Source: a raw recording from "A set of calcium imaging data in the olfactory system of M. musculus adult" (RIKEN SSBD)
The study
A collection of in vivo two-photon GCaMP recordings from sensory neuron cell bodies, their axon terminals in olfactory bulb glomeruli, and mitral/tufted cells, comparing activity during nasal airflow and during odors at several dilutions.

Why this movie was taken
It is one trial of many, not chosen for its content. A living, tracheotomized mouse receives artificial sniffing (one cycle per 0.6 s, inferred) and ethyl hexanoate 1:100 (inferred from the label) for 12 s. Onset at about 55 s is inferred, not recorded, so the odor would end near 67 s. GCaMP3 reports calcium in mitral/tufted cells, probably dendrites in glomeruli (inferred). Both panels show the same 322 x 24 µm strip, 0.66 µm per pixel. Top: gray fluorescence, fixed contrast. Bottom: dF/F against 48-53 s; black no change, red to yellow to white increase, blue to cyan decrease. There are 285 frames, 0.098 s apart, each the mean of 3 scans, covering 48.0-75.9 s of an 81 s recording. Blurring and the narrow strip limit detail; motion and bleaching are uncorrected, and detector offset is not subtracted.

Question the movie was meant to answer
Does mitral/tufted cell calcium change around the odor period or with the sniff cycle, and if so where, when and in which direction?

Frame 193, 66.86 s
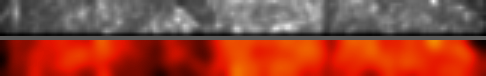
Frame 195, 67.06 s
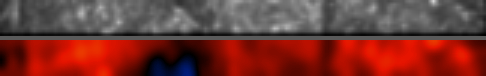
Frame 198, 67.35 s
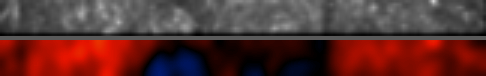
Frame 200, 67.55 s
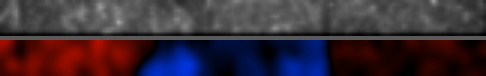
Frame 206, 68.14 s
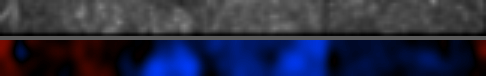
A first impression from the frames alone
The earliest strong responder stops first at odor offset. Frames: the patch, already strong at 55.17 s, is near reference by 67.35 s and mostly below it by 67.55 s. The far glomerulus and late responder are still clearly positive at 67.35 s, and the late responder is still positive at 67.55 s. The border between silent patch and active far glomerulus stays sharp. My notes record the patch stopping before the far glomerulus in three other trials. Established: a highly sensitive receptor should respond early and outlast falling odor. Inference: early response with early stop suggests faster receptor termination, stronger feedback inhibition, or silencing by neighbours that are still active, rather than one concentration threshold per glomerulus.

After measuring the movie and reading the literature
One glomerulus goes quiet first when odor ends
In four of four repeats in one mouse, when the odor stopped, one spot in the smell centre went quiet about a third of a second before an equally strong neighbour, which still answered one or two more sniffs; the cause is untested.

What could not be tested comes first: no odor trace, dilution series, sensory-terminal movie or GABA block was available, so the cause is open. What is seen concerns one pair of neighbouring mitral/tufted glomeruli in one field of one mouse.

At the end of the odor this pair, which respond about equally strongly, do not stop together. In the movie under review the 'patch' falls to half of its late-odor response at 67.07 s and the far glomerulus at 67.41 s; at one quarter the gap is 0.71 s. The order holds in 4 of 4 trials, with half-fall gaps of 0.22-0.41 s that stay within 0.22-0.47 s whatever the region or window chosen. Two trials have a sniff clock shifted by about half a cycle relative to the recording. Frame averaging, smoothing, motion and saturation cannot produce a gap of this size between regions of the same frames.

The gap has a sniff structure. The patch decays as a single exponential of 0.34-0.43 s. The far glomerulus shows one or two more sniff responses, 27-43% and then 12-21% of an odor sniff if its calcium decays like the patch's. The patch's near-zero input depends on a time constant taken from its own decay, but with a faster common constant the difference remains. A slower far constant would remove it in two trials of four.

Two parts of the first reader's account are narrowed. The patch is not the earliest responder: half-rise times tie within 0.03 s, although it leads by 10-30 ms within each sniff. The late responder outlasts it at half-fall in only 1 of 4 trials; at one quarter it does so in 4 of 4, but noisily.

Two explanations are nearly balanced. One is lingering odor read by a more sensitive far glomerulus; similar amplitude does not imply similar sensitivity (established knowledge). In 3 of 4 trials far's first extra sniff carries more input than its clean-air sniffs before odor, but in 3 of 4 trials its bump is no larger than theirs. The other is suppression or adaptation that sets in sooner in the patch, whose clean-air response is already reduced at the first sniff after odor. Against this, the far glomerulus ends at least as far below baseline. I favour residual odor only slightly.

The record has no paper text, and the source paper was not found. Glomerulus-specific offset to one odor is known for glutamate input to these cells (PMC8059884); what is left as new is the sniff-by-sniff comparison of one matched pair.

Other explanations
1. After-odor suppression or adaptation that takes hold faster in the patch than in far (about 38%; close to the reader's idea). For: before odor the patch answers clean air (decay-corrected bump 0.13-0.16); at the first sniff after odor it is already at its later, reduced level (0.04-0.08 against 0.05-0.09), while far is at 0.13-0.20 and reaches its reduced level (0.08-0.10) later. The middle zone is pushed below its later level in the first two sniffs (relative input -0.25 to -0.69). Against: far ends at least as suppressed overall (-0.14 to -0.31, patch -0.12 to -0.21), so only the speed differs; and far exceeds clean-air input in 3 of 4 trials. Whether this would be receptor adaptation, feedback or neighbours is untested.

2. Longer drive in far from its receptor or circuit (slow termination, sustained glutamate; about 10%). For: prolonged glutamate after offset is known in some glomeruli. Against: the drive is sniff-locked.

3. Slower calcium decay in far (about 5%). For: a far tau of 0.8 s removes the extra input in trials 5 and 1 (-0.01, -0.03). Against: it leaves 0.16 and 0.23 in trials 2 and 4, makes the third sniff negative, and the sniff bumps remain. No independent tau for far was measurable.

4. Processing or artefact (about 2%). Each frame is a mean of 3 scans (0.098 s) and the strip is smoothed: this can blur a 10-30 ms lead but not create a 0.22-0.47 s gap between regions in the same frames. Unsubtracted detector offset rescales dF/F but cancels in normalised half-times. Bleaching could shift the late baseline used for 'input'. Estimated shifts are at most 2-3 enlarged pixels; saturation peaks at 1.6% in the brightest frame; no duplicate frames. The excerpt ends at 75.9 s, so full recovery is not seen.

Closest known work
Nearest: PMC8059884 (passages read): glutamate input to mitral/tufted dendrites differs between glomeruli for the same odor; some return rapidly to baseline, others show prolonged increases that return slowly after offset. Same: glomerulus-specific, reproducible offset to one odor. Differs, and left as new: two neighbours of similar amplitude and tied onset, resolved sniff by sniff after offset, in calcium. This is a refinement of a known kind.

PMC6597857 (passages read): artificial inhalation; mitral/tufted responses vary in latency and duration beyond what sensory input explains. Differs: single inhalations, not odor offset.

PMC3578271 (passages read): OFF responses in juxtaglomerular neurons. Differs: a rise at offset in other cells.

PMC3610170 (passages read): mitral/tufted glomerular calcium modelled as a sum of sniff transients; sniff bursts at offset can look like responses. A caution that applies here; the passages read do not report offset order.

PMC8127944 (passages read): mitral/tufted glomeruli against a measured odor trace, deliberately excluding onset and offset.

PMC4735300 and PMC4994068 (abstracts only): odor-dependent receptor termination and presynaptic GABA sharpening in fly; analogues of the reader's mechanisms.

PMC8578712, PMC9352350, PMC6768483 and PMC4672005 (passages read): nothing on offset order in the passages read.

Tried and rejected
Onset rank from half-rise: no patch lead. Affine prediction of far from patch: in-odor correlation too loose (0.81-0.94) for the residuals to decide. Sniff phase to tell residual odor from clean-air response: the two phases differ too little. Comparing far's extra sniffs with its clean-air sniffs: mixed, more input in 3 of 4 trials but no larger bump in 3 of 4. A free exponential fit over 12 frames failed in trials 2 and 4, whose last peak it had missed; redone with bounds and the correct peak. FOV2_3 was not available.

